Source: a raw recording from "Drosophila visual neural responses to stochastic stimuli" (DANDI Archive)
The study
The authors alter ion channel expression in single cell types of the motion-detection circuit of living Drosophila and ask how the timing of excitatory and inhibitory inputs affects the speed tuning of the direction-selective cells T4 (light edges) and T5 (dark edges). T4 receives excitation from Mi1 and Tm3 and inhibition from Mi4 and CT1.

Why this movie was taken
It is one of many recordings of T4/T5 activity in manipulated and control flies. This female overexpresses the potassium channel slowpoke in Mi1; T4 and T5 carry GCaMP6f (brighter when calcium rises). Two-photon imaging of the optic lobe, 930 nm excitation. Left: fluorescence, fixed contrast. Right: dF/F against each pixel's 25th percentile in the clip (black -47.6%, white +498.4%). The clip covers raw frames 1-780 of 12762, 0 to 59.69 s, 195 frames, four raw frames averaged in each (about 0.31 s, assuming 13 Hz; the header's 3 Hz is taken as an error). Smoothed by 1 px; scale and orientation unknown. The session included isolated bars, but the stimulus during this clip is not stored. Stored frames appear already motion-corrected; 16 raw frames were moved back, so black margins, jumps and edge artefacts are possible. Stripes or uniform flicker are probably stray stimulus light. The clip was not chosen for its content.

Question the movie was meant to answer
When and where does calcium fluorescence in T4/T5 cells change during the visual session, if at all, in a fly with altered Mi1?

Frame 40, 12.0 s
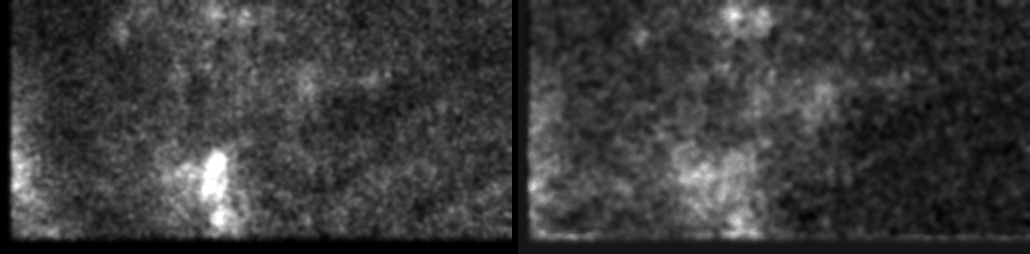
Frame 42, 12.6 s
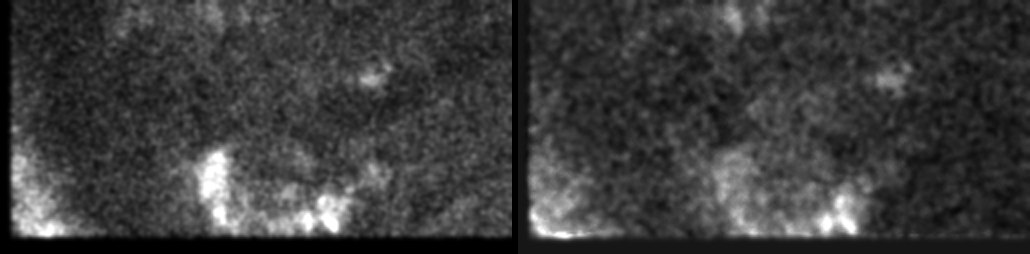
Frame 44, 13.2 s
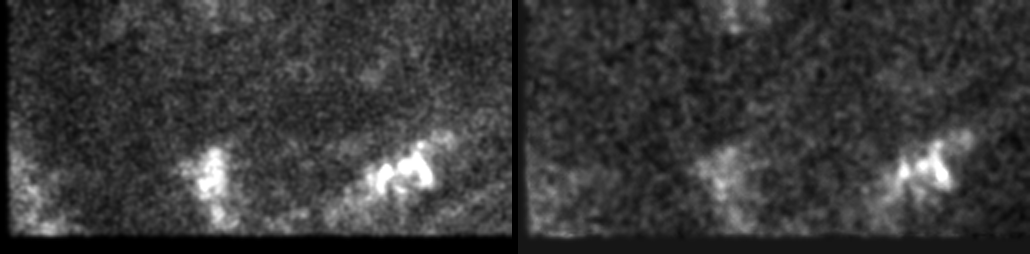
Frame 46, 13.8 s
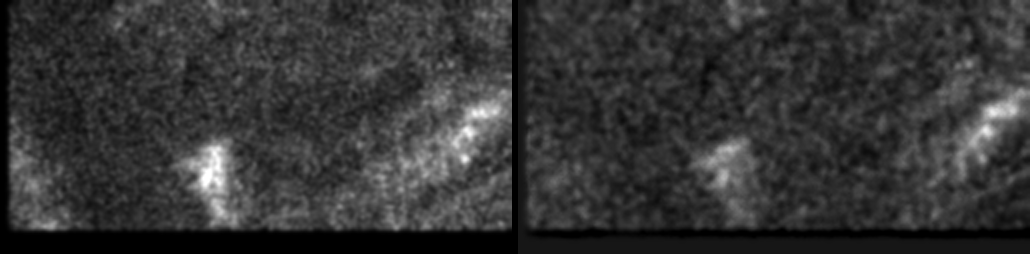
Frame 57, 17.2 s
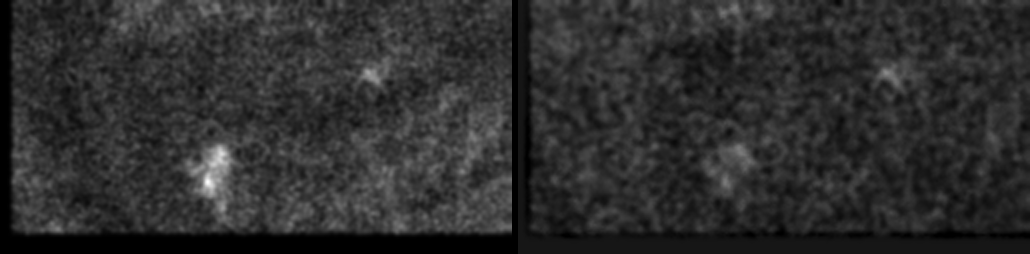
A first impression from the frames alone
Far corner may belong to a second, differently oriented retinotopic map. In the frames, the corner jumps just after the patch in the first (forward) wave: patch at 12.0 s, corner at 12.3-12.6 s. In the third (reverse) wave it jumps just before the patch: corner at 34.5 s, patch at 34.8 s. The order flips with direction, as for a real map position. But the corner lies on the side where the forward wave enters, so by simple distance it should lead in the forward wave and lag in the reverse one. Inference: the corner sees a visual position beyond the patch, so it may be a folded part of the neuropil or a second neuropil. It is established that T4 and T5 dendrites and terminals occupy separate neuropils and that the map is reversed at an optic chiasm. The notes treat the corner only as off the line of the wave.

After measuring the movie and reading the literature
Corner strip may hold a separate visual map
In one fly's visual brain, a strip at the image corner is swept by its own wave of activity that runs one way in one sweep and the other way in two later sweeps, out of step with the tissue beside it, as expected if a second, already known map of the eye lies in view.

T4 and T5 cells carry the visual field in order through three neuropils, so a stimulus crossing the eye should draw a calcium wave along each sheet of their processes and reverse when the sweep reverses. The question is whether a bright corner belongs to a different sheet.

The tests that would settle it, receptive fields, full-rate timing over all repeats and anatomy, cannot be run on this clip. The test that can be run, the order flip on further waves, is not upheld. The lower corner follows the patch by about a frame (0.3 s) in the first forward wave and leads it by about 0.6 in the third, whichever patch region is used. But in the other reverse wave it mostly lags, and the second forward wave is uninformative. That is 1 of 2 reverse waves. The upper corner never leads clearly.

What holds better is a wave inside the corner. It runs top to bottom in the first forward wave and bottom to top in both reverse waves, ordered in 3 of 4 waves. In the first wave, gap tissue nearer the corner leads and the corner follows, out of sequence for one left-to-right map. Corner timing in waves 1 and 3 matches main-tissue positions that span the patch, so it covers overlapping visual space rather than only space beyond.

Inference: a separate retinotopic strip is the best explanation, in this fly. It responds about equally to both directions, unlike the two oblique bands, which suggests a dendritic layer, but the patch is also weakly selective and the second fly's strip is mixed. A folded lobula plate remains possible: bottom-edge timing is partly intermediate, and the left body shares the corner's vertical gradient in reverse. A chiasm reversal is not shown.

Could processing have made it? Averaging four frames limits timing to fractions of 0.31 s by interpolation, so lags of a few tenths are soft; the inner wave spans 1.3-1.9 frames and is visible frame by frame. Shifted and blanked frames spoil wave 2 and precede wave 4. Registration offsets do not explain the brightening. One plane and a 60 s excerpt leave few repeats.

Another fly, rec_15983074, has a strip in the same corner whose upper four blocks run in order forward and broadly backwards late in reverse; its lag does not flip. That is 1 of 5 movies, in part. It carries a different manipulation, so nothing points to slowpoke in Mi1.

The source paper could not be opened; the record is silent. Nearest known is the anatomy of the second optic chiasm, with retinotopic activity already imaged in related sheets. This is expected anatomy seen in activity: probably real, and ordinary.

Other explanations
1. One continuous map on a curved or folded lobula plate (about 25%). For: bottom-edge timing at x75-105 is intermediate (39.3-39.5) between body and corner (40.3), the left body shares the corner's near-vertical gradient in reverse, and mid-body isochrones tilt 31 deg. Against: the gap at y150-180 leads rather than being intermediate, and the corner lacks opposite-preference sublayers.
2. Response delay rather than position (about 10% as the main cause). For: corner lags the patch in reverse wave 4 and the upper corner lags in both directions; mean of forward and reverse times 76.2-76.5 against 75.8-76.2 for body x140-380. Against: delay alone cannot reverse the wave inside the strip.
3. Registration shift or rim pixels (under 3%). Against: interior pixels, dim in equally shifted frames, ordered reversal.
4. Stray stimulus light, or chance order in few waves (together under 5%). Against: the wave moves within the strip and decays over seconds; 3 of 4 waves are ordered and agree with direction.

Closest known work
Nearest: PMC6797552 (opened, passages). EM of the second optic chiasm: the antero-posterior axis inverts between medulla and lobula, fibres to the lobula plate do not decussate, and lobula and lobula plate face each other at right angles to the medulla. Same: several differently oriented maps of one visual field. Differs: anatomy, no activity. Left as new: at most the activity picture of two such maps in one plane.
PMC12724164 (opened, passages): T4 dendrites in medulla layer 10, T5 in lobula layer 1, outputs in lobula plate. Anatomy. It cites 'Development of Concurrent Retinotopic Maps in the Fly Motion Detection Circuit' (PMC5889347, could not be opened).
PMC8769539 (opened, passages): GCaMP6f in T4/T5 terminals, receptive fields linked to lobula plate position. Terminals only.
PMC10115446 (opened, passages): bar sweeps in both directions; a retinotopic wave in T3 dendrites of medulla layer 9. Different cell.
PMC5047565 (opened, passages): topographic T4/T5 terminal responses.
PMC7069908 (opened, passages): review, same layout.

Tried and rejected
Margin shift as cause: rejected. One fixed lag for the whole corner: rejected. Lag flip as a repeatable sign: not upheld in reverse wave 4 or in rec_15983074. 'Corner sees only positions beyond the patch': rejected, range x183-274 spans the patch at 210. Forward wave 2 as a repeat: uninformative. Steepest-rise timing: too coarse, but agrees in waves 1 and 3 for the main patch region (lower corner 41 against 40; 113 against 114), ties in wave 2, and is affected by blanked frames in wave 4. Pixelwise horizontal gradient in the corner: not trusted, dim pixels blend with body signal. Needed but impossible here: 13 Hz timing over all repeats, receptive fields from isolated bars, anatomy of the plane, chiasm-type mirror reversal (no orientation).

